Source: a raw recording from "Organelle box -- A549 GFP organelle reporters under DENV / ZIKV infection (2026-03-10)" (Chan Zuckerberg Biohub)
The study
Live A549 human lung adenocarcinoma cells, each well carrying one GFP-tagged organelle marker (NPM1, H2BC21, ACTB, SLC3A2 or G3BP1), were imaged in 3D every 6 h on a spinning-disk confocal in two uninfected replicate wells, one Dengue-infected well and one Zika-infected well. The collection allows each marker to be compared across these conditions over time.

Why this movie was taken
It is one uninfected control field (well B4) of the SLC3A2 set, one of 31 uninfected fields (wells A4, B4) beside 16 Dengue (C4) and 16 Zika (D4) fields. It was not chosen for any event. Left: GFP-SLC3A2, a plasma membrane marker, as a maximum projection that may not span the whole cell depth (gamma 0.7, brightest parts can saturate). Right: label-free phase of the same field, one plane, reconstructed from brightfield. Four frames, at 0, 6, 12 and 18 h after the first frame; 0.353 µm per pixel. No virus was added to this well; in the infected wells filming began a few hours after virus addition. No bleaching, drift or focus correction; cells can move, divide or detach unseen between frames.

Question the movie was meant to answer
Without virus, do the distribution and brightness of GFP-SLC3A2, and the shape, number and position of the cells, change over 18 h, and if so how?

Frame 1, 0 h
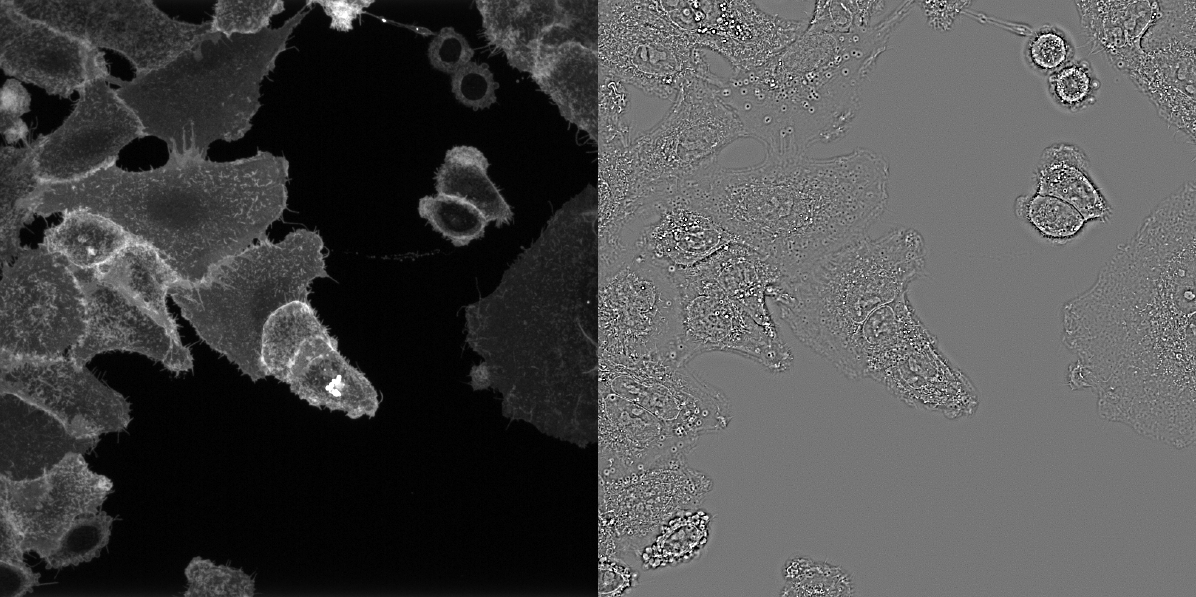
SLC3A2 (CD98hc) is a single-pass surface glycoprotein that carries amino acid transporters such as LAT1 and xCT to the plasma membrane and also binds β-integrins, linking nutrient uptake to adhesion and growth. In this uninfected well, its GFP-tagged form outlines A549 cells, a motile, proliferating epithelial-like line, giving the baseline against which virus-driven changes in surface or cell number can be judged.

At the start, the cells form a subconfluent patch beside open substrate. GFP-SLC3A2 lies mostly at the surface: it marks cell borders, fine edge protrusions and short curved streaks across the broad cells, probably microvilli or small membrane folds. Nuclear regions stay darker. Broad, flat cells are dim and compact ones brighter, which may reflect stacked or folded membrane in the projection as much as expression. One compact cell holds an intense cluster, possibly endosomes or lysosomes, though adhering debris is not excluded.

Finger-like protrusions bridge a gap between two neighbours, and a faint dotted track crosses bare substrate, perhaps membrane left by a migrating cell. Two rounded cells touch each other, with a thin strand running from one toward a bright neighbour; they could be recent daughters or poorly attached cells. Later frames should help decide.

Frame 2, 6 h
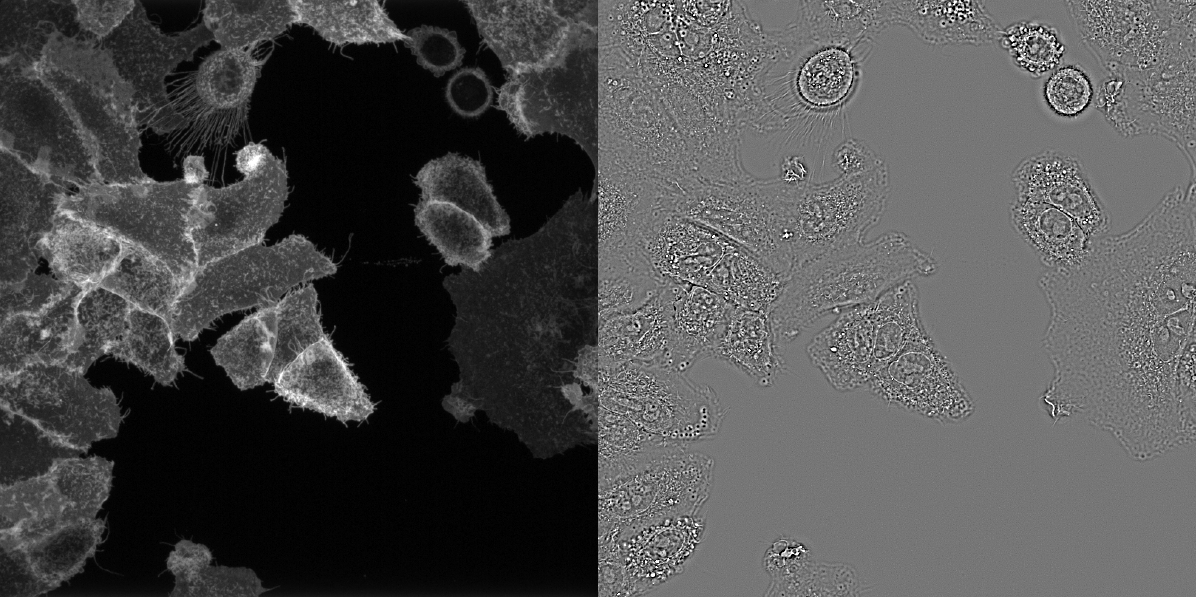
The culture is remodelling as proliferating, motile cells, while SLC3A2 stays mainly at the plasma membrane. Near the upper edge of the patch, a cell about 20 µm across has rounded up, leaving a fan of GFP-lined retraction fibres over ground that a flat cell covered at 0 h. This is probably mitotic rounding, in which cortical tension rises while integrin-anchored membrane tethers preserve footholds for respreading; the phase view shows no clear nuclear outline in it. Detachment is the alternative, and no chromosomes are labelled.

Below it, a border now separates two flat cells where one broad cell lay, and the bright compact pair has become three cells, each with a nucleus. Division probably explains both, but neighbours could also have moved in between frames. The isolated pair has spread by more than a third in area while staying joined, and now touches the large dim cell, which has advanced its edge and shows two nuclei.

The two round cells have enlarged, from about 12 to 16 µm across for the smoother one, and the other has become oval, with a ring of blebs and a visible nuclear outline. That one is therefore in interphase and may be starting to spread, so neither long mitosis nor simple poor attachment fits it well. The intense cluster is gone, so it was not a stable feature; shed debris now seems more plausible.

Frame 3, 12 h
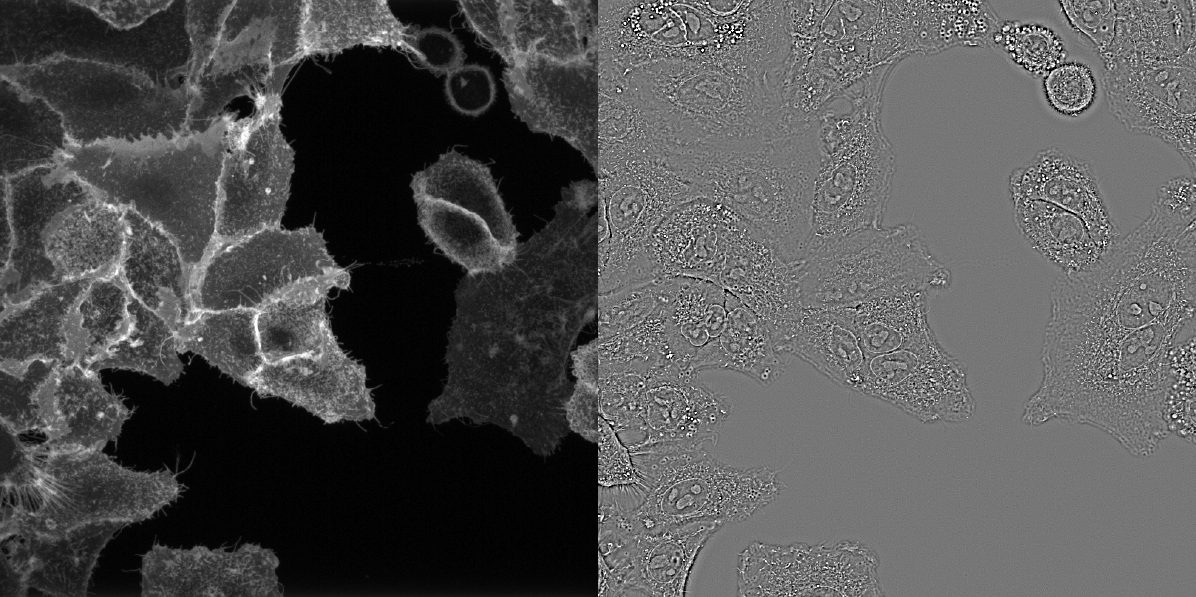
The patch is closing up into a more continuous sheet: cells cover about 63% of the field, against roughly half at the start. SLC3A2 stays mostly at the plasma membrane, and its mean signal over the covered area is about a fifth above the 0 h level, a modest rise that may reflect cell contacts, thicker cells or newcomers as well as more protein. The separate trio has joined the main group, and flat cells now fill most of the gap beneath the former rounded cell. Broad GFP-rich bands mark many contacts; one has a serrated edge, probably a lamella overlapping its neighbour, so two membranes add up in the projection without needing more SLC3A2.

The fibre-anchored cell is no longer round, and spread cells occupy its place. This fits mitotic exit and respreading along the fibres, but the daughters cannot be identified and detachment remains possible. Another compact cell with radiating fibres, cut off at the field edge, may be rounding or retracting.

The joined pair keeps its contact with the large dim cell, whose two nuclei again have no clear GFP border between them, so it is probably binucleate. Of the two round cells, one is still a smooth sphere, while its blebbing partner is drawn out toward the bright neighbour it touches, with its nucleus visible; it looks like an interphase cell slow to spread. The dotted track persists, consistent with membrane left on the substrate.

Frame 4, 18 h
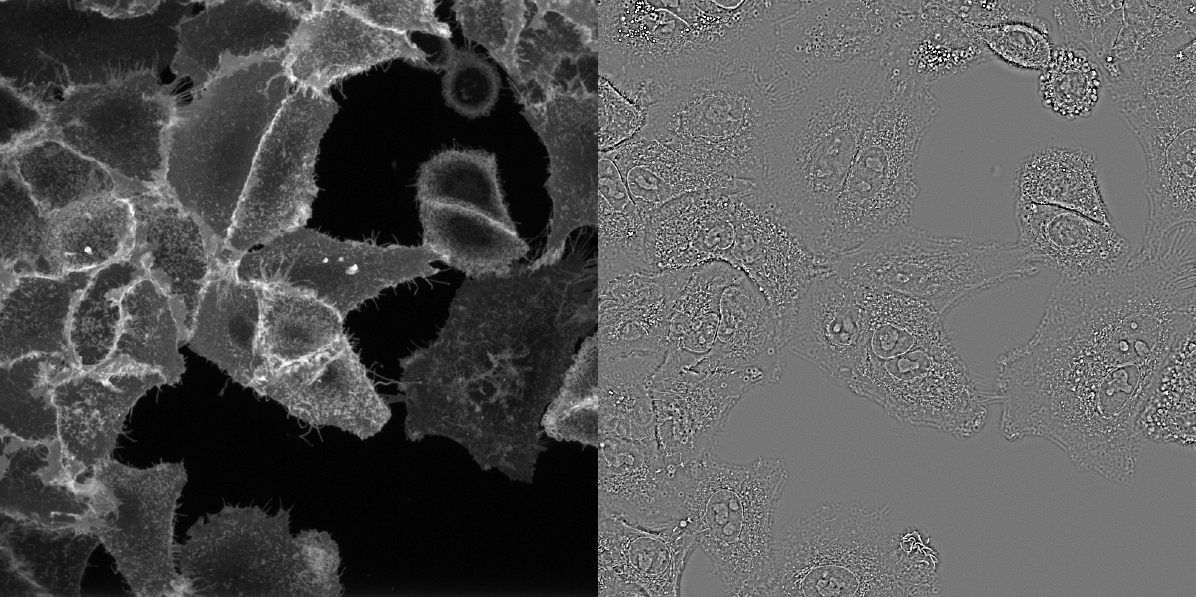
The uninfected cells keep spreading and joining, now covering about three quarters of the field, without any wholesale relocation of GFP-SLC3A2; its mean signal over the covered area is no higher than at 12 h. The flat cell beside the former dotted track has elongated along roughly that path and reached the isolated pair, closing off a pocket of bare substrate. Its fringe of fine protrusions fits migration, probably driven by actin and integrin adhesion, though whether the track guided it is unknown. The trio also reaches the large dim cell through thin protrusions.

Higher up, two flat neighbours appear to have pivoted around each other. A shorter stretch of broad, frayed border still joins what are probably the same two cells that shared the serrated band, so their overlap shrinks and turns rather than vanishing. The narrow, straight border beside it is a different contact, already present at 12 h. At the field edge the compact cell with radiating fibres is gone and flat cells occupy its place, so it probably respread or moved out. Brighter puncta on the extending cell could be endosomes or adherent debris.

The dim cell still shows two nuclei with no GFP border between them, strengthening the binucleate reading; the branched GFP over it is probably membrane folds. The oval member of the round pair is now lens-shaped, a step further toward spreading. The other is still round but now carries a ring of blebs and a visible nucleus, as its partner did earlier, so both may be passing, at different times, through the same slow attachment.

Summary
SLC3A2 carries amino acid transporters to the plasma membrane and binds β-integrins, so GFP-SLC3A2 reports the surface through which these A549 cells feed, adhere and touch neighbours. At 0 h the cells form a loose patch beside bare substrate, with GFP on borders, protrusions and fine surface folds. At 6 h one cell has rounded up on GFP-lined retraction fibres, probably for mitosis, the bright compact pair has become a trio, probably by division, and the isolated pair has spread to touch the large dim cell. By 12 h spread cells occupy the rounded cell's place and the trio has joined the main group. By 18 h an elongated cell has reached the pair and enclosed a pocket of bare substrate. Of the two long-rounded cells, one turns oval and then lens-shaped, while the other stays round and begins to bleb. Migration, spreading and probably division raise the covered area from about half to three quarters of the field, while SLC3A2 stays mainly at the surface. Six-hour gaps hide the intermediate steps.

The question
Partly answered. GFP-SLC3A2 keeps its surface distribution in all four frames. Its mean signal over the covered area rises by about a fifth from 0 to 12 h and then levels off; three other uninfected fields rise by about 4 to 22% over 18 h, so a small upward shift can occur without virus. More contacts and overlapping membranes, thicker cells, newcomers, focus or higher expression could each contribute. Its local pattern does change: more bright contacts appear at 12 and 18 h as cells meet, probably because apposed or overlapping membranes add up in the projection. The intense cluster at 0 h is gone by 6 h. Cell shape and position change clearly, through rounding (6 h), spreading (6 and 12 h) and elongation (18 h). Covered area grows at every step (about 51, 57, 63 and 74%), and it also grows in the three other uninfected fields. Cell number appears to rise, but it was not counted, and division, entry into the field and detachment cannot be separated. Saturation and partial depth limit comparison, and infected wells were not compared here.

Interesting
1. A dotted GFP track stays on bare substrate from 0 to 12 h, and by 18 h a cell has extended along roughly its path. It may be retraction-fibre remnants or migrasomes, which in zebrafish embryos attract migrating cells [PMC11473597]. Membrane origin is fairly likely; guidance is speculative. Test with TSPAN4 co-labelling, minute-scale imaging and track removal.

2. The large dim cell shows two nuclei from 6 h on, with no GFP border between them at 12 and 18 h, so it was probably binucleate before or soon after filming began. Failed cytokinesis or fusion could explain this; binucleation is likely. Its low signal may mean lower expression or membrane spread thin. Test with DNA and membrane dyes, lineage tracking and GFP integrated over the full depth.

3. Two touching round cells take turns at blebbing: one blebs at 6 and 12 h and is lens-shaped by 18 h, while the other is a smooth sphere until it blebs at 18 h. Nuclear outlines appear in the first from 6 h and in the second at 18 h, which argues against lasting mitotic arrest. Slow attachment through a blebbing stage is plausible with low to moderate confidence; stress or early death is not excluded for the cell still round. Test with a chromosome marker, a viability dye and minute-scale imaging.

